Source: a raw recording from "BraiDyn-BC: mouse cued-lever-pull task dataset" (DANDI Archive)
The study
25 water-restricted, head-fixed mice trained over 15 sessions to pull a lever with the right forelimb within 1 s of a tone and hold it for water, during wide-field cortical imaging.

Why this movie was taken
One recording of many, made to link cortical activity to behaviour during learning; this excerpt was not chosen for its content. Awake female VG1-GC#125 (VGluT1-Cre::Ai162, 201 days), day 5. GCaMP6s in excitatory neurons reports population calcium, not single cells, through intact skull. Olfactory bulbs top, visual cortex bottom, left hemisphere left. Left panel: blue-excited fluorescence, fixed contrast. Right panel: blue minus violet dF/F against each pixel's 25th percentile in this clip, -5.9% (black) to +41.6% (white); brighter means more active, but some blood-flow signal remains on vessels. 0 to 59.4 s, 199 frames about 0.3 s apart, each averaging 9 raw frames, so faster changes are blurred. No spatial scale; no bleaching correction. Tones: 3.9 and 30.7 s (successful pulls; water 4.0, 31.0 s); 11.7, 16.3, 21.1 s (missed). Longest pulls: 3.9-7.0 and 31.0-37.3 s, with licking; briefer pulls and licks also occur outside rewarded trials. Body movement is high in the first 2 s.

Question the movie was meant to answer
How, if at all, does activity across dorsal cortex vary with tones, pulls, licking, water and body movement?

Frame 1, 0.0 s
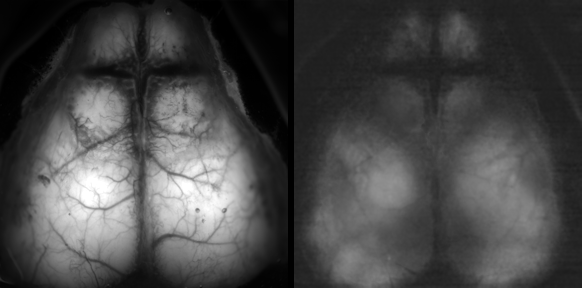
Excitatory neurons across the mouse's dorsal cortex are partly active before any tone, in a pattern that fits an animal already moving. These VGluT1-lineage cells carry GCaMP6s, which brightens when spiking and synaptic input let calcium in, then decays over roughly a second. Each patch therefore pools the cell bodies, dendrites and axons of many neurons, weighted toward the upper layers. Frontal motor areas, somatosensory cortex, midline retrosplenial cortex and posterior visual cortex exchange signals with one another and with the thalamus. Since the right forelimb pulls the lever, its main cortical representation lies in the left hemisphere. The experiment asks how tone, pull, licking and reward recruit this network on day 5 of training.

At this moment dF/F is moderately raised over both parietal somatosensory regions, most compactly in a left medial patch probably near the limb or trunk map, and in posterolateral, probably visual, cortex. The olfactory bulbs are also raised, perhaps with sniffing. Frontal cortex is only slightly raised, and the posterior midline, including retrosplenial cortex, is lower. Body movement is high now, so sensory feedback and arousal are likely drivers, though one frame cannot separate them or exclude residual blood-flow signal.

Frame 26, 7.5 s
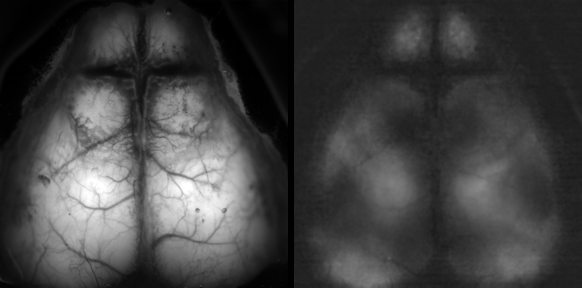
Dorsal cortex passes from a movement-linked active state through a quiet pause into a broad, bilateral response around the rewarded pull. Frontal calcium joins briefly, peaking at 0.9 s at about 15% after a short pull at 0.3 s, then everything collapses by 2.4 s as the high-movement period ends, which strengthens the earlier link to movement or arousal. Just before the tone, at 3.6 s, most of cortex is near its lowest level and the olfactory bulbs dip below baseline, perhaps because sniffing changed.

From 3.9 s, with tone, pull and licks, both lateral frontal areas rise first and reach just over 20% at 4.5 s. By 5.1 s they are already fading although pulling and licking continue, while activity extends back to parietal and visual areas. A right-forelimb command alone would favour the left hemisphere, so licking, posture and reward-related arousal probably contribute; tone, pull and water come too close together to separate. The transient midline signal follows veins and lasts about as long as the pull, so it is probably residual blood flow or movement-linked.

After lever release, at 7.5 s, medial frontal cortex has quietened, while paired medial parietal patches, probably limb or trunk somatosensory cortex, posterior visual areas and the recovered bulbs stay active. Continuing sensory feedback could sustain this, alongside slow GCaMP6s decay.

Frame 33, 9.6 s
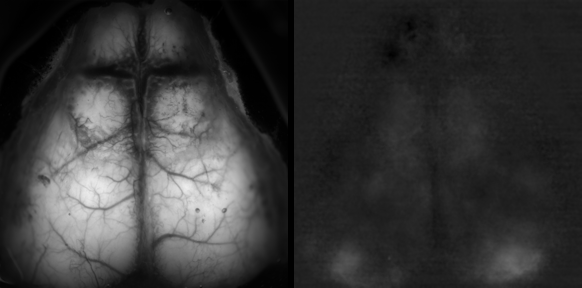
Cortical excitatory neurons are driven again after the lever is released, then most of the network shuts down together. Calcium in the paired parietal patches, probably limb or trunk somatosensory cortex, climbs from about 14% to 21% by 8.1 s, along with visual cortex and the olfactory bulbs. This rise weakens my suggestion that slow GCaMP6s decay sustained the 7.5 s pattern; fresh input must contribute. Licking stopped at 7.0 s, but a brief pull is recorded at 7.6 s, so limb or postural movement is the likelier source.

Between 8.4 and 9.3 s the signal collapses about as fast as GCaMP6s can decay, so firing probably dropped abruptly. Lateral frontal and somatosensory cortex fall first, dipping below baseline; the left parietal patch outlasts the right. The dip could mean suppressed ongoing firing or incompletely corrected blood flow. By 9.6 s lateral cortex has returned near baseline and medial frontal cortex is very faintly raised, while the left bulb dips below baseline.

Posterolateral visual areas stay active longest, so they are not simply following the somatosensory drive. No tone occurs here, so the shutdown is not tone-evoked; it resembles the earlier pause at 2.4 s.

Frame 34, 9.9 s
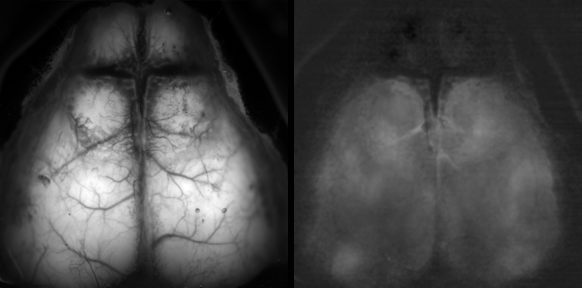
Excitatory neurons in both hemispheres switch back on together as the mouse licks, ending a pause of less than a second. Within one frame, calcium rises from near baseline by roughly 10 percentage points across frontal motor and somatosensory cortex, slightly more in paired frontal patches and along the lateral somatosensory margin. GCaMP6s rises quickly enough to follow such a burst. Licks are recorded at 9.8-10.1 s with no pull, so a right-forelimb command is not needed; orofacial movement with an arousal surge is the likelier shared drive, carried by thalamic, callosal and neuromodulatory inputs, and its near-symmetry fits. No tone occurs until 11.7 s, so this recruitment needs no cue.

The olfactory bulbs stay low and the posterolateral visual patches barely change, so the drive is not uniform. Retrosplenial cortex rises less, and the parietal patches do not lead as they did after release.

Paired bright and dark vessel edges betray slight motion, but the residual displacement is too small to account for a rise of this size.

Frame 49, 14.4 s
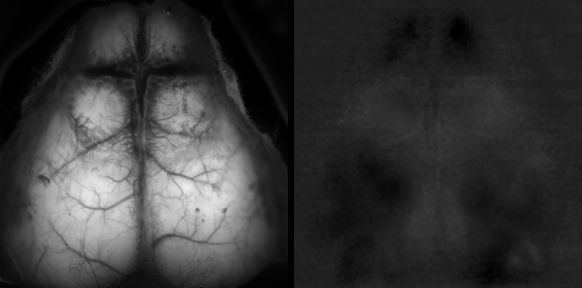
The excitatory network completes another cycle: the frontal-lateral burst gives way to parietal and visual activity, then to widespread quiet. By 10.8 s calcium has shifted into the paired parietal patches, probably limb or trunk somatosensory cortex, peaking above 20% around 11.4 s with visual cortex active. Since this precedes the 11.7 s tone, the tone did not start it. Body movement is high from 10 to 12 s and low from 12 to 14 s, so movement and its sensory feedback plausibly drive both the rise and the fall.

After the missed tone, no broad response like that around the rewarded pull appears. Lateral frontal cortex is low and both parietal patches are already fading at 12.0 s. The olfactory bulbs, already rising before the tone, stay raised through 12.9 s and then drop, perhaps tracking sniffing.

At 13.8 s only retrosplenial and frontal cortex remain faintly raised. Parietal and visual territories become darkest where they had been most active, so reduced firing or delayed, undercorrected blood flow could contribute. My earlier "below baseline" dips need not mean active suppression: baseline is merely each pixel's 25th percentile. By 14.4 s lateral frontal cortex edges up again on both sides as licking begins.

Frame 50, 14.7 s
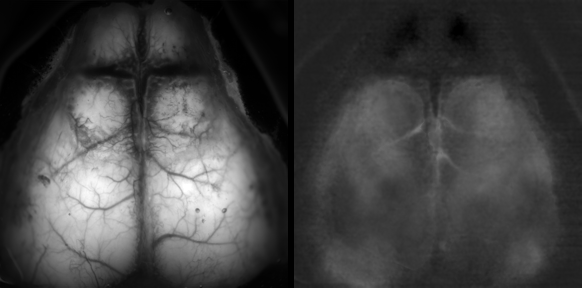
Excitatory neurons across both hemispheres switch on together again during a licking bout, ending the quiet that followed the missed tone. Licks run from 14.4 to 15.2 s; the faint frontal rise that began with them becomes a steep one here, strongest in lateral frontal cortex at about 12%, while the medial territories that had been faintly raised, including retrosplenial cortex, gain less than the lateral frontal areas. The next tone is at 16.3 s, so this is a second uncued onset like that at 9.9 s, and again licks without a pull accompany it. Orofacial movement with an arousal surge is therefore the likeliest shared drive, reaching cortex through thalamic and neuromodulatory inputs.

This time posterolateral visual cortex joins immediately, so the recruited areas vary between bursts. The left parietal patch lags, consistent with its later peak in the previous cycle. The olfactory bulbs stay low, which argues against a uniform illumination change.

Veins joining the midline brighten at the same moment. Neurally evoked blood flow usually lags activity, so a venous volume shift linked to movement is more likely; the residual brain displacement is too small to create the cortical rise.

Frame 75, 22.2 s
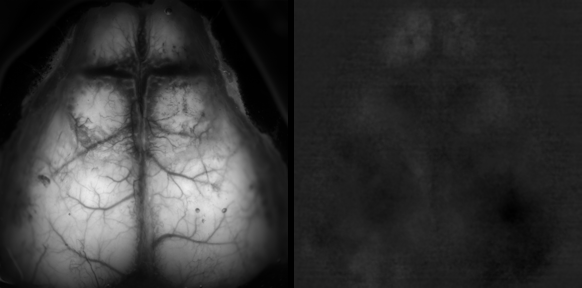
Excitatory neurons repeat the frontal-lateral to parietal-visual sequence, then fall quiet as the olfactory bulbs follow their own course. By 15.9 s, paired parietal patches, probably limb or trunk somatosensory cortex, and visual cortex are strongly active, so the 16.3 s tone did not start this response. Lateral frontal calcium rises again at 16.8-17.1 s, especially on the left, together with licks at 16.7-16.9 s, so licking explains it at least as well as the missed tone.

By 18.6 s cortex has dimmed while both bulbs are bright, and they stay high through 21.0 s. This opposition rules out a single global arousal signal. Changed sniffing or odour input to mitral and tufted cells, probable sources of this VGluT1-lineage signal, is plausible. Cortex partly recovers, with frontal areas at 18.9-19.2 s and the parietal patches at 19.5 s; no pull or lick accompanies this, but body movement is high.

After the missed tone at 21.1 s, lateral frontal and far-lateral cortex rise on both sides from about -3% to +4% by 21.9 s while the bulbs fall. This could be a small tone response or another unlogged movement; one such change cannot tell. At 22.2 s nearly everything is quiet, lowest in right posterolateral cortex, with no response approaching the rewarded one.

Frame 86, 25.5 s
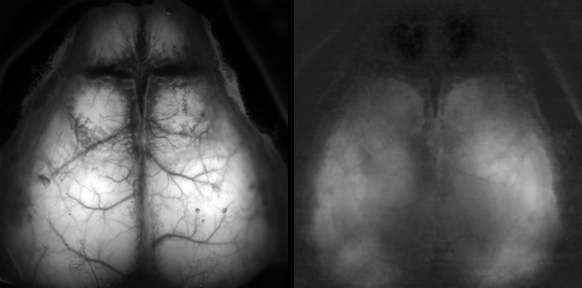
Excitatory neurons run through another uncued frontal-to-parietal cycle, then begin a second, more lateral burst. No tone occurs after 21.1 s, but licks at 22.7-23.1 s coincide with the 22.8 s rise across frontal and medial cortex, while right posterolateral cortex stays low. Both parietal patches follow, the right slightly stronger at first and the left brighter from 23.4 to 24.0 s, around a brief pull at 23.7 s. By 24.0 s frontal cortex is fading as parietal and visual areas stay active, consistent with sensory feedback following movement.

By 25.5 s frontal and lateral cortex have switched on again, during a pull at 25.3-25.6 s. The lateral somatosensory margin, dim on both sides at 24.9 s, is now the most active region, at about 25% on the right and 19% on the left. The stronger side is ipsilateral to the lever arm, so bilateral whisker, face or postural input probably adds to whatever the right-forelimb pull contributes.

The olfactory bulbs are again low at burst onsets and high during the parietal phase, perhaps because sniffing is coordinated with movement. Their plunge below baseline by 25.5 s is fast for GCaMP6s decay, but uncorrected fluorescence falls too, so subtraction alone did not create it.

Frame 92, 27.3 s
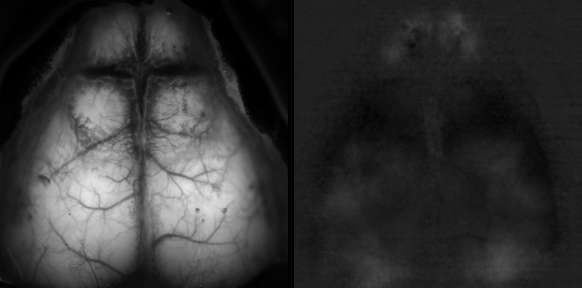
Excitatory neurons bring the lateral burst to a brief peak and then fall quiet within about 1.5 s, again without a tone. Calcium is highest at 25.8 s along the right lateral somatosensory margin, near 30%, with frontal and visual cortex also active on both sides; pulls at 25.3-25.6 and 26.0-26.7 s bracket this peak. Lateral frontal cortex and that margin then fall fastest, while the paired parietal patches and posterolateral visual cortex, especially on the right, outlast them. The parietal patches climb to their maximum with the rest at 25.8 s and then fade, without the separate later climb seen at 8.1 s, so brief input during the pulls plus GCaMP6s decay could suffice. The shutdown also appears as dimming in the uncorrected fluorescence, so subtraction alone did not create it.

The olfactory bulbs recover as cortex declines, peak around 26.4-26.7 s, then fall too. Bulb and cortex therefore probably receive offset drives within one behavioural cycle, perhaps sniffing after movement. By 27.3 s visual cortex stays faintly active while lateral frontal cortex sits below baseline, where delayed blood flow may contribute.

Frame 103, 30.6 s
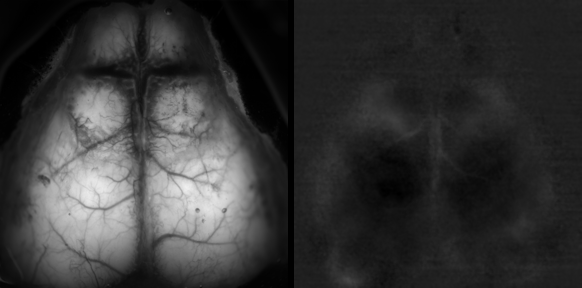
Excitatory neurons enter an unusually quiet somatosensory state while neighbouring networks stay weakly active. By 27.9 s calcium is low in the paired parietal patches and the olfactory bulbs. Small paired medial frontal areas and lateral cortex then rise at 28.8 s and peak near 5% at 29.1 s, followed by visual and retrosplenial activity at 29.4 s, while the parietal patches stay dark. By 30.0 s frontal cortex has faded and the low region has widened, yet posterior visual cortex, especially on the left, remains raised. The frontal-to-parietal sequence is therefore not obligatory. Body movement is at one of its lowest levels from 28 to 30 s, so the mouse is nearly still and little limb or trunk feedback arrives, though bright veins warn that blood flow may deepen the dark areas.

Lateral frontal cortex rises faintly on both sides at 30.3 s, before the 30.7 s tone, perhaps preparing the pull. At 30.6 s, in a frame that includes the tone, it has not risen further and is slightly weaker on the right. Low parietal activity also preceded the first rewarded tone, whereas these patches were active or fading around the missed tones. Stillness might favour detection, but five tones cannot establish that.

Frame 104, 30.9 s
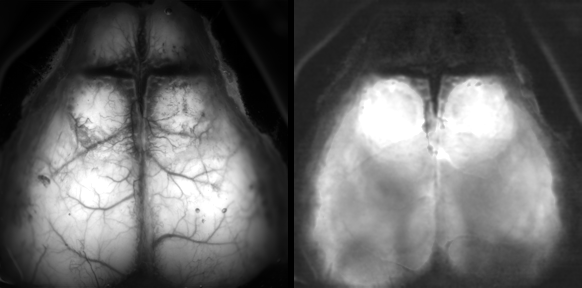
Excitatory neurons in both frontal motor areas ignite together as the mouse pulls and begins to lick, 0.2 to 0.5 s after the tone began. Within one frame, calcium rises from near baseline to beyond the display ceiling in paired frontal territories, with a strong rise along both lateral margins and a weaker one in retrosplenial cortex. The frame that contained the 30.7 s tone showed no such rise, and the missed tones evoked nothing comparable, so sound alone is an unlikely cause; a cue turned into action, with licking and arousal, fits better. The pull and water at 31.0 s and licks from 31.1 s are too close to separate here.

The saturated area is larger on the left, where frontal cortex was already faintly raised, consistent with a right-forelimb contribution, but clipping hides the peaks. The parietal patches rise less, as expected if limb or trunk feedback comes later, and the olfactory bulbs stay low, as at earlier onsets. Sharp vessel edges, and faint edges outside the brain, indicate movement, but the residual displacement could change such broad signals by only about 1%, against a frontal rise of about 40%.

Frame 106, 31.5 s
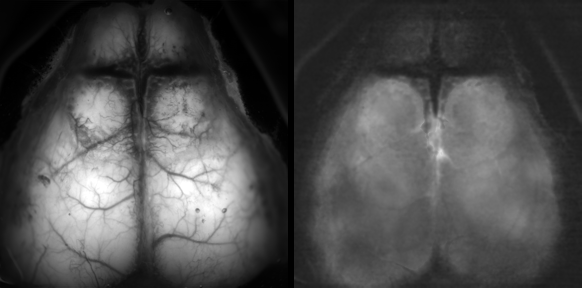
The excitatory network sharply reduces its frontal burst within about 0.6 s, although the pull continues to 37.3 s and licking has begun. Frontal calcium falls by about a third per frame, from clipped to roughly 30% by 31.2 s and 20% by 31.5 s, and the lateral margins and retrosplenial cortex fall too. Strong frontal recruitment therefore accompanied movement onset, not the holding of the lever, which probably needs less cortical drive, although water delivery at 31.0 s also overlaps.

The signal halves in about half a second, close to the 0.4-0.65 s half-decay of GCaMP6s transients in other transgenic mice [PMC4177405]. The synchronous firing itself must therefore have been brief, and what remains is largely the indicator decaying; uncorrected frontal fluorescence falls at the same rate.

A left lateral frontal patch remains slightly brighter, compatible with right-forelimb or licking control. Both parietal patches, darker than their surroundings at 30.9 s, now fade more slowly than the lateral margins, perhaps as limb feedback arrives. The bulbs recover slightly, and persistent midline brightness follows veins.

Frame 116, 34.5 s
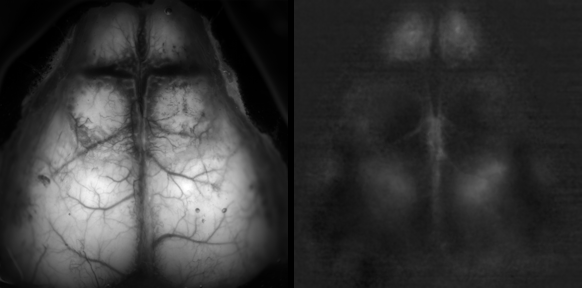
Excitatory neurons settle from the broad pull-onset response into a sparser state while the mouse holds the lever and licks. Between 31.5 and 32.1 s, widespread calcium drops, leaving paired parietal patches, probably limb or trunk somatosensory cortex. They outlast the fall by over two seconds, too long for GCaMP6s decay alone, so sensory input probably continues. The left patch is stronger at 33.0 s but the right dominates at 33.9 and 34.5 s, so feedback from the right forelimb cannot be the only driver, as I had suggested for the left; bilateral posture or licking movements may contribute.

A small pair of far-lateral patches strengthens by 33.6-33.9 s and largely fades by 34.5 s, perhaps secondary somatosensory or face cortex engaged by licking. Medial frontal cortex falls low despite the ongoing hold, supporting onset-weighted frontal recruitment. Visual cortex also fades, unlike after the first reward. Meanwhile the olfactory bulbs climb steadily, again out of step with cortex, perhaps as sniffing resumes or changes.

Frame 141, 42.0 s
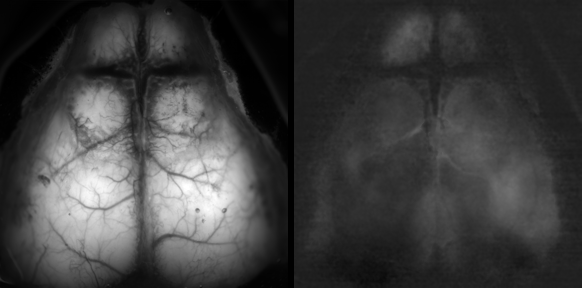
Excitatory neurons keep somatosensory cortex engaged until the hold ends, then return to uncued bursts that differ between hemispheres. The paired parietal patches last through 36.9 s and are faint by 38.4 s, after release at 37.3 s, supporting sustained posture, limb or licking input. The far-lateral patches return from 35.4-35.7 s, more strongly on the left, so their earlier fading was only a lull. Left lateral frontal cortex also rises by 35.7 s, showing that holding is not uniformly low in frontal drive; adjustment of the right forelimb or licking could explain it.

After release, posterolateral visual cortex recovers while the bulbs stay high. At 39.3-39.6 s a broad burst favours left frontal and far-lateral somatosensory cortex, about twice the right, and the bulbs are below baseline. It begins with a short pull and licks at 39.1-39.4 s, so here a contralateral right-forelimb contribution is plausible. A second pull, at 39.7-40.6 s, brings no new frontal rise. Activity shrinks toward the right lateral margin by 40.8 s, and all of this cortex is at or below baseline by 41.4 s. A separate onset then begins on the right lateral margin at 41.7 s and spreads to retrosplenial and frontal cortex by 42.0 s, around a lick at 42.1 s and just before a pull. Its right-sided start suggests left whisker, face or postural input.

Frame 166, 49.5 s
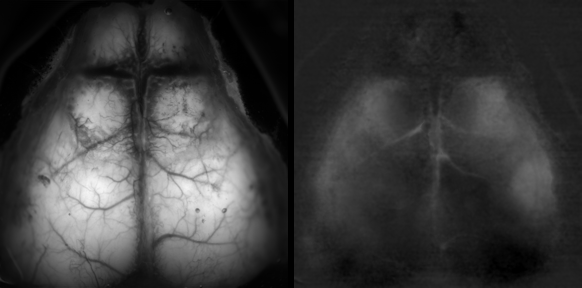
Excitatory neurons finish one uncued burst, run a complete cycle and begin another, each with a recorded movement and none with a tone. The burst that began at 42.0 s peaks at 42.3-42.6 s across frontal, parietal and lateral cortex, stronger in the right parietal patch, during a pull at 42.2-42.5 s; unusually, the olfactory bulbs are already high. By 43.2 s cortex is quiet while the bulbs stay bright. Retrosplenial cortex then rises beside dark parietal patches, reaching about 8% at 44.7 s, much as at 13.8 s before an earlier burst. Midline and somatosensory networks can thus oppose one another, probably in a still moment before movement.

With pulling and licking from 45.1 to 46.4 s, both frontal-lateral territories are strongly active by 45.6 s and the bulbs low; by 46.5-47.1 s activity has moved to the paired parietal patches and visual cortex as the bulbs recover. Quiet at 48.3-48.9 s gives way to a small patch on the right lateral margin at 49.2 s and, with the pull at 49.5 s, to a weaker frontal-lateral burst, strongest along that margin, perhaps from left whisker or face input.

The midline veins brighten in both later bursts but not at 47.1 s, which fits movement-linked venous volume change better than slow blood flow.

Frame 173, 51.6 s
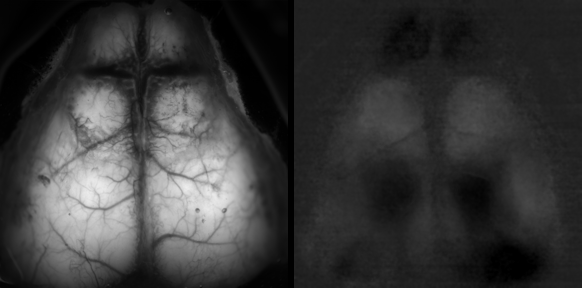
Excitatory neurons cut this uncued cycle short once its movement ends, then restart in frontal cortex while the parietal patches stay silent. The burst, which accompanies a pull at 49.5-49.9 s and a lick at 49.6 s, spreads across frontal and lateral cortex on both sides at 49.8-50.1 s; both parietal patches join, the left more strongly at about 10% against 6%. By 51.0 s both parietal territories are dark, with left visual cortex still faintly raised. A parietal phase outlasting the frontal one is therefore not obligatory, perhaps because the movement was brief and limb or trunk feedback ended early.

The olfactory bulbs peak at 50.4-50.7 s, then fall below baseline by 51.3 s, before frontal cortex switches on at 51.6 s. This new drive is nearly symmetric and includes medial frontal cortex, with retrosplenial cortex faintly raised. No pull or lick is recorded in this frame, so it may reflect movement preparation or arousal rather than a right-forelimb command alone.

The midline veins lose most of their brightness within 0.3 s and stay dark at this onset, supporting venous volume change over slow blood flow, and showing that frontal recruitment does not depend on that artefact.

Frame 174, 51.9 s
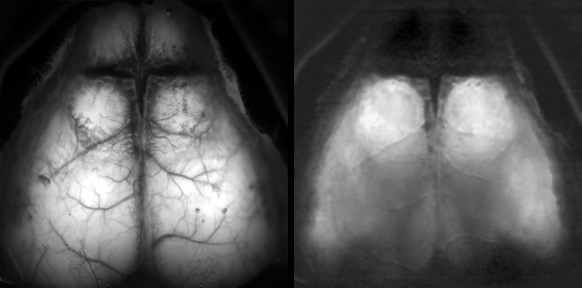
Excitatory neurons turn the faint frontal recruitment of 51.6 s into one of the strongest bursts in this excerpt, as the mouse pulls the lever with no tone or water. The pull runs from 51.9 to 52.4 s, with licks at 52.0-52.3 s. Within one frame, calcium climbs steeply in paired frontal motor territories, to about 31-37%, and along both lateral somatosensory margins, approaching the 30.9 s response. That response also followed a faint frontal rise, so a small frontal lead of about 0.3 s may mark building movement preparation. The cue and reward I linked to the 30.9 s burst are therefore not needed for a response of this scale; a self-initiated pull with licking and arousal is enough.

The frontal response leans only slightly to the left, which argues against a right-forelimb command alone. The parietal patches rise from dark to only moderate levels, consistent with later limb or trunk feedback, while posterolateral visual cortex stays low and the bulbs remain below baseline, so the drive is selective. Vessel edges and faint outlines outside the brain confirm movement, but the residual displacement could add well under 1% to a signal this large.

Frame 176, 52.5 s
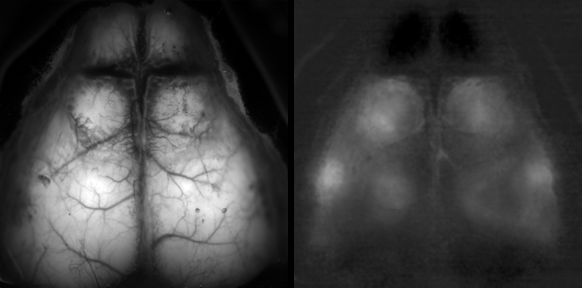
Excitatory neurons cut back the uncued burst within 0.6 s, leaving focal activity where drive probably continues. Frontal calcium falls from near the display ceiling to about 10-17%. The pull itself ended at 52.4 s and the licks at 52.3 s, so this decline cannot separate movement onset from the end of movement, unlike the fall during the long hold after 31.0 s. It runs at about the speed of GCaMP6s decay or slightly faster, so frontal firing must have nearly stopped; delayed blood volume may deepen the drop.

The broad lateral response contracts to a compact far-lateral patch on each side. The left patch holds above 20% while its surroundings fade, so input there probably persists briefly; similar patches accompanied licking during the rewarded hold, making face or secondary somatosensory cortex plausible. Left lateral frontal cortex and a left parietal patch also stand out, compatible with right-forelimb involvement. The parietal patch outlasts its surroundings without clearly rising, so the later limb feedback I suggested is not yet shown.

The olfactory bulbs dip further instead of recovering as cortex fades, so their usual offset is not fixed, perhaps because sniffing has not resumed.

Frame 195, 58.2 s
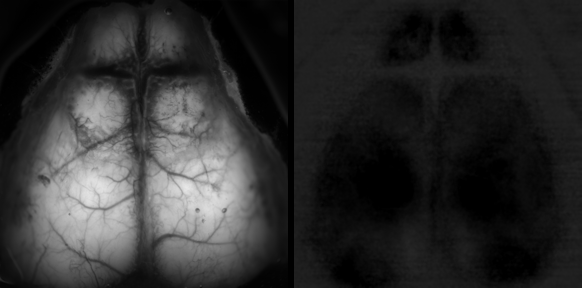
Excitatory neurons finish the uncued burst with parietal activity, make two weaker reactivations, then sink into deep quiet. By 53.4 s frontal calcium is near baseline while paired parietal patches, probably limb or trunk somatosensory cortex, remain active, after a last brief pull at 52.8 s. They then rise afresh on both sides to about 10% at 53.7-54.0 s, together with frontal cortex at 5-7%, so new drive arrives rather than one response lingering; no pull or lick accompanies it. The far-lateral patches have faded by 53.4 s, so the persistent input I inferred there was brief. The olfactory bulbs rebound strongly by then, so their usual offset from cortex was delayed, not lost.

Near-quiet at 55.2 s gives way at 55.8 s to a frontal-lateral burst during a pull at 55.6-56.3 s with a lick at 55.7 s, peaking at 56.1 s with far-lateral patches and little parietal activity. The bulbs are low at its onset and rise by 56.4 s as cortex declines, their usual order.

By 58.2 s the parietal patches and bulbs are well below baseline, and raw fluorescence over parietal cortex has also dimmed. Lower firing fits, though delayed blood flow may deepen it. This resembles the parietal quiet before the rewarded tones but arises without a cue, so it probably reflects behavioural state rather than tone anticipation.

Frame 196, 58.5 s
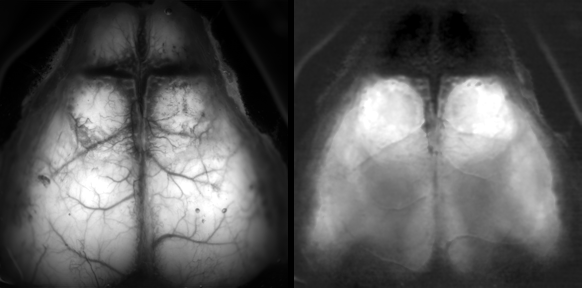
Excitatory neurons break out of deep quiet into a strong, uncued burst as the mouse pulls at 58.6-58.9 s and licks at 58.7 s, with no tone or water nearby. Within one frame, calcium rises from baseline or below to the display ceiling in parts of both lateral frontal motor territories, and more moderately along the lateral somatosensory margins and in retrosplenial cortex. This matches the scale of the 30.9 and 51.9 s bursts, but frontal cortex showed no rise at 58.2 s. The faint frontal lead I linked to movement preparation is therefore not required, or is too brief for this sampling.

The two frontal territories reach similar levels, near 40%, with clipping slightly more extensive on the right, ipsilateral to the lever arm, so licking, face or postural movement with arousal probably adds to the right-forelimb command. The parietal patches rise but stay below their surroundings, again fitting later limb or trunk feedback. The olfactory bulbs stay below baseline and far-posterior visual cortex stays low, so recruitment is selective. Vessel edges and outlines outside the brain confirm movement, but the residual displacement is far too small to produce a rise of this size.

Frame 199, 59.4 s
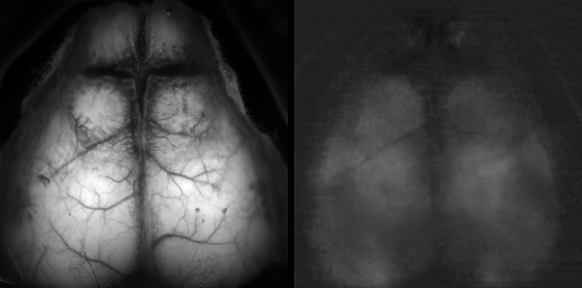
Excitatory neurons let this uncued burst decay within 0.9 s as the pull ends at 58.9 s, and the balance of activity passes from frontal motor to parietal and visual cortex. Frontal calcium drops from clipped to about 30% by 58.8 s, while the lateral somatosensory margins hold slightly longer; both then fall steeply to about 5-8% by 59.4 s. This is near the fast end of GCaMP6s decay, so frontal firing probably stopped almost at once, with blood volume perhaps deepening the fall. A further pull at 59.3 s has raised no new frontal burst in this frame.

The paired parietal patches, at about 11%, now stand out because they fade less than their surroundings, so this frame does not show the rising limb or trunk feedback I expected. Far-posterior, probably visual, cortex does brighten, mainly on the left, as the rest declines, suggesting fresh, delayed input. The olfactory bulbs stay low through 59.1 s and then return to about baseline, again out of step with cortex.

Across the clip, strong frontal onsets occur with and without tones or water but mostly with a recorded pull or lick, so they follow movement and its arousal more closely than sound. Whisker, face and postural movements remain unrecorded.

